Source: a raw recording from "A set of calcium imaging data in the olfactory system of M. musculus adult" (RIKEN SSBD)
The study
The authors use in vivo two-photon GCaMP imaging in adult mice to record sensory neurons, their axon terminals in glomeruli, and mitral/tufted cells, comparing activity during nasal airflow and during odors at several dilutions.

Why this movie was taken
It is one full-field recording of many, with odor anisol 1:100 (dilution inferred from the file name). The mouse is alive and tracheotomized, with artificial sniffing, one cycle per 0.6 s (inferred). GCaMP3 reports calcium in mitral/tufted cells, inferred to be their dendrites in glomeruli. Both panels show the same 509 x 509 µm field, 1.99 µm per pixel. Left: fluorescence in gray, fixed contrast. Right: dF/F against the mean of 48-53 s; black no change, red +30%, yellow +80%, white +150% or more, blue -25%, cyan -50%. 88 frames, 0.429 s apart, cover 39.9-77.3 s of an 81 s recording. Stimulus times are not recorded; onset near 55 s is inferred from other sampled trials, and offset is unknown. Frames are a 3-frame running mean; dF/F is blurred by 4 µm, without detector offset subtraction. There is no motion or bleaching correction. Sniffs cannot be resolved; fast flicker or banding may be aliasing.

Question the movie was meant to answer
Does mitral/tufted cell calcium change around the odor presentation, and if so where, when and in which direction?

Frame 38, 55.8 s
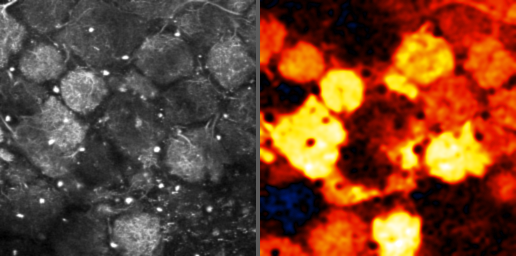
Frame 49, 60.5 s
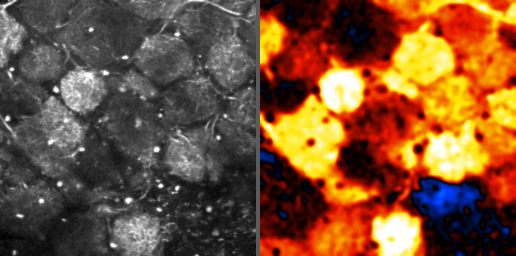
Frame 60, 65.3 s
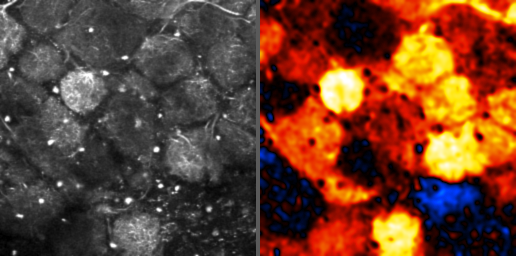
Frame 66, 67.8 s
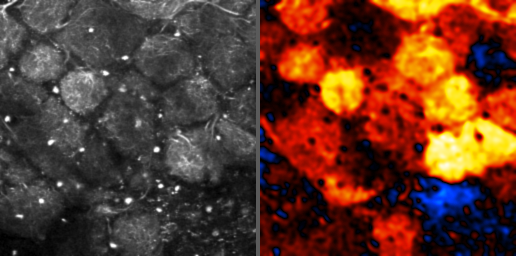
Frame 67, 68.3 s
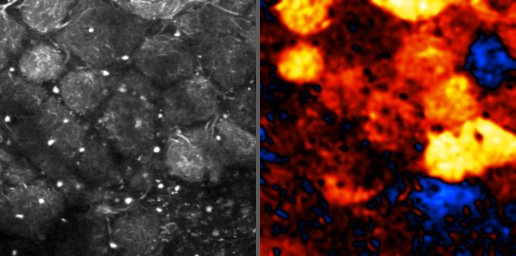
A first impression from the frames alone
Decline during odor seems to predict the post-odor undershoot. Seen: the outer upper-right glomerulus loses most of its response during odor and then undershoots by 20-25%. The upper-left edge, small right-edge and large left-of-center territories also decline during odor and end mildly or clearly low. The right-of-center glomerulus and the one above it hold their response and remain 40-50% high. The round one left of center also holds during odor and barely undershoots. Exceptions are the round upper-left glomerulus, which declines but rebounds, and the lower-left one, which undershoots after very weak excitation. Inference: one slow process per glomerulus, such as receptor adaptation, transmitter depression or inhibition, could both trim the odor response and leave the tufts less responsive to airflow.

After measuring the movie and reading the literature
Fading during odor only weakly foretells later dip
In one mouse's smell centre, units whose response fades more during an odor tend to be less active afterwards (135 of 190 pairs of units agree), but the fading does not set how deep the dip is, and equally fading units can end far above or below their starting level.

The causal tests could not be run: there are no axon-terminal recordings, sniff times, other odors or mice in reach. What follows is one field of one mouse, three trials of the same odor.

Mitral/tufted tufts here answer anisol with patterns that differ sharply between neighbouring glomeruli yet repeat across the three trials. The first reader proposed that a glomerulus fading during odor will undershoot afterwards, through one slow process. A trend is there; that meaning is not supported.

Over 20 excited regions, decline and level 5-10 s after offset correlate at -0.60 (CI -0.83 to -0.21); 135 of 190 pairs agree. The sign survives different trials, unsmoothed frame sampling, nine window choices and detector pedestals, though pedestals halve the dip size. Image shift is at most 0.35 pixel.

The examples need correcting. The colour panel turns white near +150%, which hid large declines: right-of-center loses 41% yet remains about 100% high, while bottom-center loses 46% and ends 7% low. Of six strong decliners, three end below baseline in every trial; of fourteen weaker ones, two do. Only outer upper-right and upper-left edge are clear excited undershooters.

Against one slow process: among seven excited regions ending near or below baseline, decline does not rank depth (+0.18); across trials within a glomerulus there is no link (-0.09); outer upper-right declined 105, 88 and 72% but ended at -29, -33 and -29%. Two territories dip with little excitation.

My reading, inferred at about 60%, has two parts. Excitation that lingers or restarts after offset makes most of the correlation. Where it ends, ongoing activity seems lost. Shared fluctuation shrinks in 6 of 7 regions below baseline, not in the small right-edge one. Pre-odor fluctuation ranks dip depth in ten regions (-0.89; -0.60 to -0.88 when the dip comes from another trial; one stricter version -0.54, p=0.11). Within a glomerulus the link is only -0.35 (p=0.055), and over all 24 regions it is absent. A sniff-alias peak occurs in all trials of the lower-left unit and two of the suppressed one, none of outer upper-right, and also in a region that does not dip, so the airflow link stays weak. The test was chosen after seeing the data.

The nearest paper opened, PMC8059884, already reports adapting, tonic and suppressive glomerular dynamics and reads suppression as reduced excitatory drive. Only the comparison of decline or prior activity with the dip is left, and I found neither in the passages read; the source paper was unavailable.

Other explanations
1. One slow process per glomerulus setting both decline and dip (reader's idea), about 15%. Seen for: rho -0.60, 135 of 190 pairs. Seen against: no ranking among seven undershooting or near-baseline ROIs, no within-glomerulus link, N versus G, M and L. A slow process scaled by each glomerulus's baseline drive could escape part of this.

2. Inhibition outlasting the odor (bulbar or at the receptor), about 40% as a contributor to (2), not exclusive of it. M is suppressed from about 57 s in 3/3 trials beside excited G. Not separable from adaptation without terminals.

3. Slow offset decay, odor retention or indicator kinetics as the whole story, about 10%. For: still-excited ROIs dominate the spread. Against: levels below baseline are not a slow decay of excitation.

4. Bleaching, focus or motion, under 5%. Shift at most 0.35 px; Q and W end +0.06 and 0.00; traces reproduce. Note that weakly responding R ends +0.13 to +0.17, so not every weak area returns to baseline.

5. Processing. Display clipping produced the reader's 'holds' label for G, A and N. Running mean: the trend survives every third frame (-0.64). Detector offset: adding or removing a pedestal keeps the sign (-0.53 to -0.61) but changes depth, D from -0.33 to -0.16, so absolute dip sizes are uncertain. Blur can mix neighbours in small ROIs; larger ROIs alone give -0.69. The 3-frame mean weakens sniff-rate fluctuation, so alias amplitudes are only relative.

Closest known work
Nearest opened: PMC8059884 (passages; eNeuro 2021), mouse glomerular glutamate onto mitral/tufted cells. Same: adapting, tonic, facilitating and suppressive dynamics differing by glomerulus, some returning slowly after offset, and suppression below baseline read as reduced excitatory drive. Left as new: only the comparison of decline with post-odor level, and of pre-odor fluctuation with dip depth, over about 12 s of anisol in one field.

PMC8474650 (passages; 2021): mitral/tufted output declines over repeated odor more than receptor input, heterogeneously; repeated pulses, not undershoot.

PMC4585128 (passages; 2015): a 30 s odor reduces later glomerular responses for minutes, attributed to the periphery; later test odors, not resting level.

PMC11908152 (passages; preprint 2025): heterogeneous excitation and suppression by concentration; no post-odor level in the passages read.

PMC6666444 (Lecoq 2009): could not be opened. PMC3578271: abstract only.

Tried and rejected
- Early response size as predictor of post level: rho 0.11, p=0.64.
- Decline across trials within a glomerulus, and decline among undershooters: no link.
- Pre-odor fluctuation across all 24 ROIs: -0.20, p=0.34.
- Checkerboard ROI halves share blur noise; repeated with left and right halves.
- Post/pre fluctuation ratio versus post level (rho 0.88): partly expected, since brighter and decaying signals fluctuate more; not used as evidence outside dimmed ROIs.
- Bleaching, focus, motion; pedestal, running mean, window choice.

